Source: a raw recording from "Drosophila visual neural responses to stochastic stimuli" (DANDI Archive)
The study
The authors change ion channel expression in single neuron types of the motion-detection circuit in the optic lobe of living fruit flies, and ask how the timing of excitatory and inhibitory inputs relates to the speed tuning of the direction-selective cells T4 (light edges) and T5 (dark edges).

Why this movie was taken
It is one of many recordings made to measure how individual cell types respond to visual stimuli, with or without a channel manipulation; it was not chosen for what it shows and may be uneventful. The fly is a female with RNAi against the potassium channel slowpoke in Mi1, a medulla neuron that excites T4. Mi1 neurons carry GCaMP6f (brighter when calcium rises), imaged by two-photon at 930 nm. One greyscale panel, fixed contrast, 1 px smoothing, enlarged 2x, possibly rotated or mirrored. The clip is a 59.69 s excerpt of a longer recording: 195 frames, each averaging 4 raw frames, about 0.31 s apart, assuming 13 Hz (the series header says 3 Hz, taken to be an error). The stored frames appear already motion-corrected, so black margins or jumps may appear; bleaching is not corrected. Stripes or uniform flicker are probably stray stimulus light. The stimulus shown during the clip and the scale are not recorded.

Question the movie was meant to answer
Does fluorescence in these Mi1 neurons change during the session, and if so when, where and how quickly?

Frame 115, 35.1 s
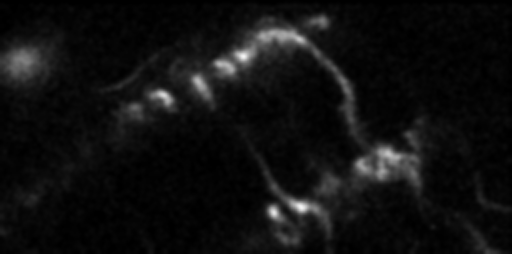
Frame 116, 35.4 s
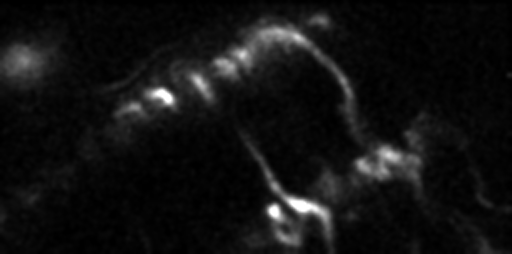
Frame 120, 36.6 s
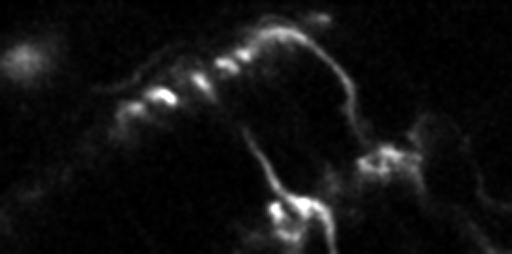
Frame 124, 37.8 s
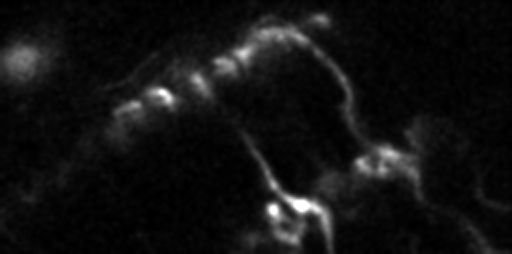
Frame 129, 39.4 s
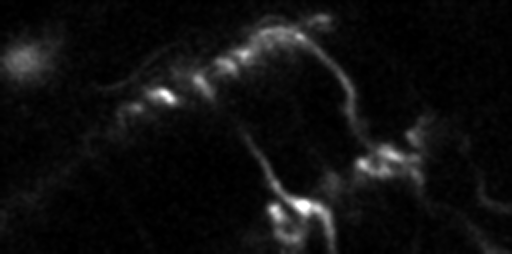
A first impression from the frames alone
A single Mi1 column enters a raised-calcium state for about 11 s while its neighbours stay out. Frames: the second-layer swellings and the distant outer arbor rise together about fourfold between 34.5 and 35.7 s, ease to a plateau by about 39 s, fade from 43 s and are mostly off by 48.6 s. Outlines and widths do not change, and the brightest column does not join. Known: Mi1 is a graded columnar ON cell, and slowpoke is a calcium-activated potassium channel that helps repolarize neurons. Inference: the state could be sustained local light, or an intrinsic long depolarization favoured by weak repolarization. A control-fly clip also had an isolated brightening lasting several seconds, so slowpoke loss is not needed to explain it.

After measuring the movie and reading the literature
One Mi1 cell stays bright about ten seconds
In one fly whose Mi1 cells carry RNAi against a potassium channel, a single Mi1 cell brightened four- to seven-fold within about a second and stayed bright for about ten seconds while three nearby arbors brightened only briefly; this full rise happened once in the clip, and what caused it is not known.

What would decide this is missing: the stimulus log, a structural marker, voltage, the rest of the recording and a control fly under the same part of the programme. The cause is untested.

Seen. Mi1 is a columnar ON cell that passes light increments to T4. In one slowpoke-RNAi fly, one Mi1 cell brightens in its inner arbor, neurite and outer arbor together, 4.5- to 6.9-fold, reaching half maximum at 35.2-35.3 s, holding a plateau and falling through half at 43.4-44.9 s. Its pattern is preserved and drift is small. The peak is clipped, so folds are lower bounds. Averaging four raw frames could blur the onset by 0.3 s but not create the plateau.

The first description needs two changes. Three neighbouring arbors do join, 1.2- to 2.5-fold, but leave within about two seconds; their share of the rise disappears on the plateau, so steady optical spill is not the reason. And the cell was already raised at the start, so the clip holds one complete rise and one decay whose onset was missed.

Stray display light gives a partial clock. A para-RNAi fly over the same session frames shows the same stray-light course. There, 65 of 65 column-sweeps respond and return within 3-5.5 s, and one sweep falls 1.4 s after this onset. Stray light on the plateau is unchanged. A ten-second light on this cell alone is therefore unlikely, but a small patch is not excluded.

The leading reading, at about 40%, is a brief shared drive after which one cell failed to return. It is barely ahead of a spontaneous or health-related episode, at about 38%. A full rise followed only 1 of 6 sweeps. Coincidence has roughly a 30% chance. Sweep-locking in this fly fails without the event, although several boxes exceed off-sweep windows at other sweeps. Hardly anything here answers the later light step, and the brightest column never responds.

A uniform search found no such plateau in the control, Shaker-DN or one slowpoke-RNAi fly. Apparent plateaus in the para fly came from motion-correction margins. The remaining slowpoke-RNAi fly has 5-6 s runs that follow an apparent periodic stimulus. These flies mostly saw other parts of the session, and one responded to nothing, so absence is weak evidence and slowpoke is not implicated.

The source paper could not be opened. The nearest work opened lists Mi1 responses as transient. No single-cell Mi1 plateau was found in print. Aligning the whole recording with the stimulus log, and counting such episodes per cell in control and slowpoke-RNAi flies, would settle it.

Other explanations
Spontaneous, network- or health-driven episode that coincides with a sweep: about 38%. For: 1 of 6 sweeps followed by the state; weak or no answers to the light step; brightest column never responds; cell already raised at clip start; general dimming from about 33 s. Against: three neighbouring arbors brighten in the same second.

Ordinary response to a local light lasting about 10 s: about 12%. For: a column-sized patch need not change stray light; receptive fields may differ between flies; another slowpoke-RNAi fly holds responses for 5-6 s under an apparently periodic stimulus. Against: 65 of 65 para column-sweeps return, no extra stray light, neighbours brief.

Normal Mi1 variability or recurrent drive, unrelated to slowpoke: about 6% alone, and compatible with the first two. For: the control has isolated brightenings of 2-3 s half-width. Against: 0 control plateaus, under a different part of the session.

Movement, focus, processing or display artefact: about 4%. Averaging 4 raw frames can smear onset by about 0.3 s but cannot make a ten-second plateau. Projection: the record describes one imaging plane and no projection, so overlap of cells in depth is possible only within the optical section. Motion correction produced false plateaus at the black margin of the para movie, but this cell does not sit in such a margin in the frames viewed. Clipping flattens the peak only. The excerpt cannot show how often this happens and hides the first episode's onset. A depth shift is disfavoured by the whole-cell, two-layer rise and preserved pattern, not excluded without a structural marker.

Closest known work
Nearest opened: PMC12672718 (passages), a connectome model fitted to published step responses that lists Mi1 as transient. Same cell type; a model of normal flies. Left as new: one Mi1 cell staying raised for about ten seconds beside arbors that do not.

PMC8891015 (passages): whole-cell Mi1 recordings, ON and OFF edges. Same cell; no slowpoke manipulation and no seconds-long plateau in the passages read.

PMC6079023 (passages): Mi1 calcium during 1-8 s of L1 drive. Seconds-long input, but reports decreases averaged over layers.

PMC3628981 (passages): slowpoke mutants and RNAi in larval motor output; broadened action potentials and 'abnormal regenerative responses' are cited, yet mutant burst durations fell. Same gene, other cells, no imaging.

PMC11452489 (abstract only, a check, not opened): plateau depolarizations behind large calcium transients in cultured neurons.

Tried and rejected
NMF: split one event over several components; box traces used instead.
Circular-shift sweep-locking: no box significant once the 36.6 s sweep is removed.
Two-axis sweep-offset model: 0.02 for three neighbour arbors only with the event included; without it 0.07-0.43.
Per-sweep peak ratios: the maximum over a window is biased upward, so they were set against windows away from sweeps; the end arbor then passes at only 2 of 5 testable sweeps (36.6 and 54.1 s).
Automated widths: over-6-s control and para events are stretches between dips or near-zero baselines.
Uniform long-run detector: 25 para runs looked like counter-examples; they came from a baseline pulled down by black margins (23 frames over half black in two of the regions) and vanished when those frames were excluded.
Second slowpoke-RNAi fly as replicate: no response to sweeps (mean change about -1%), so it tests nothing.

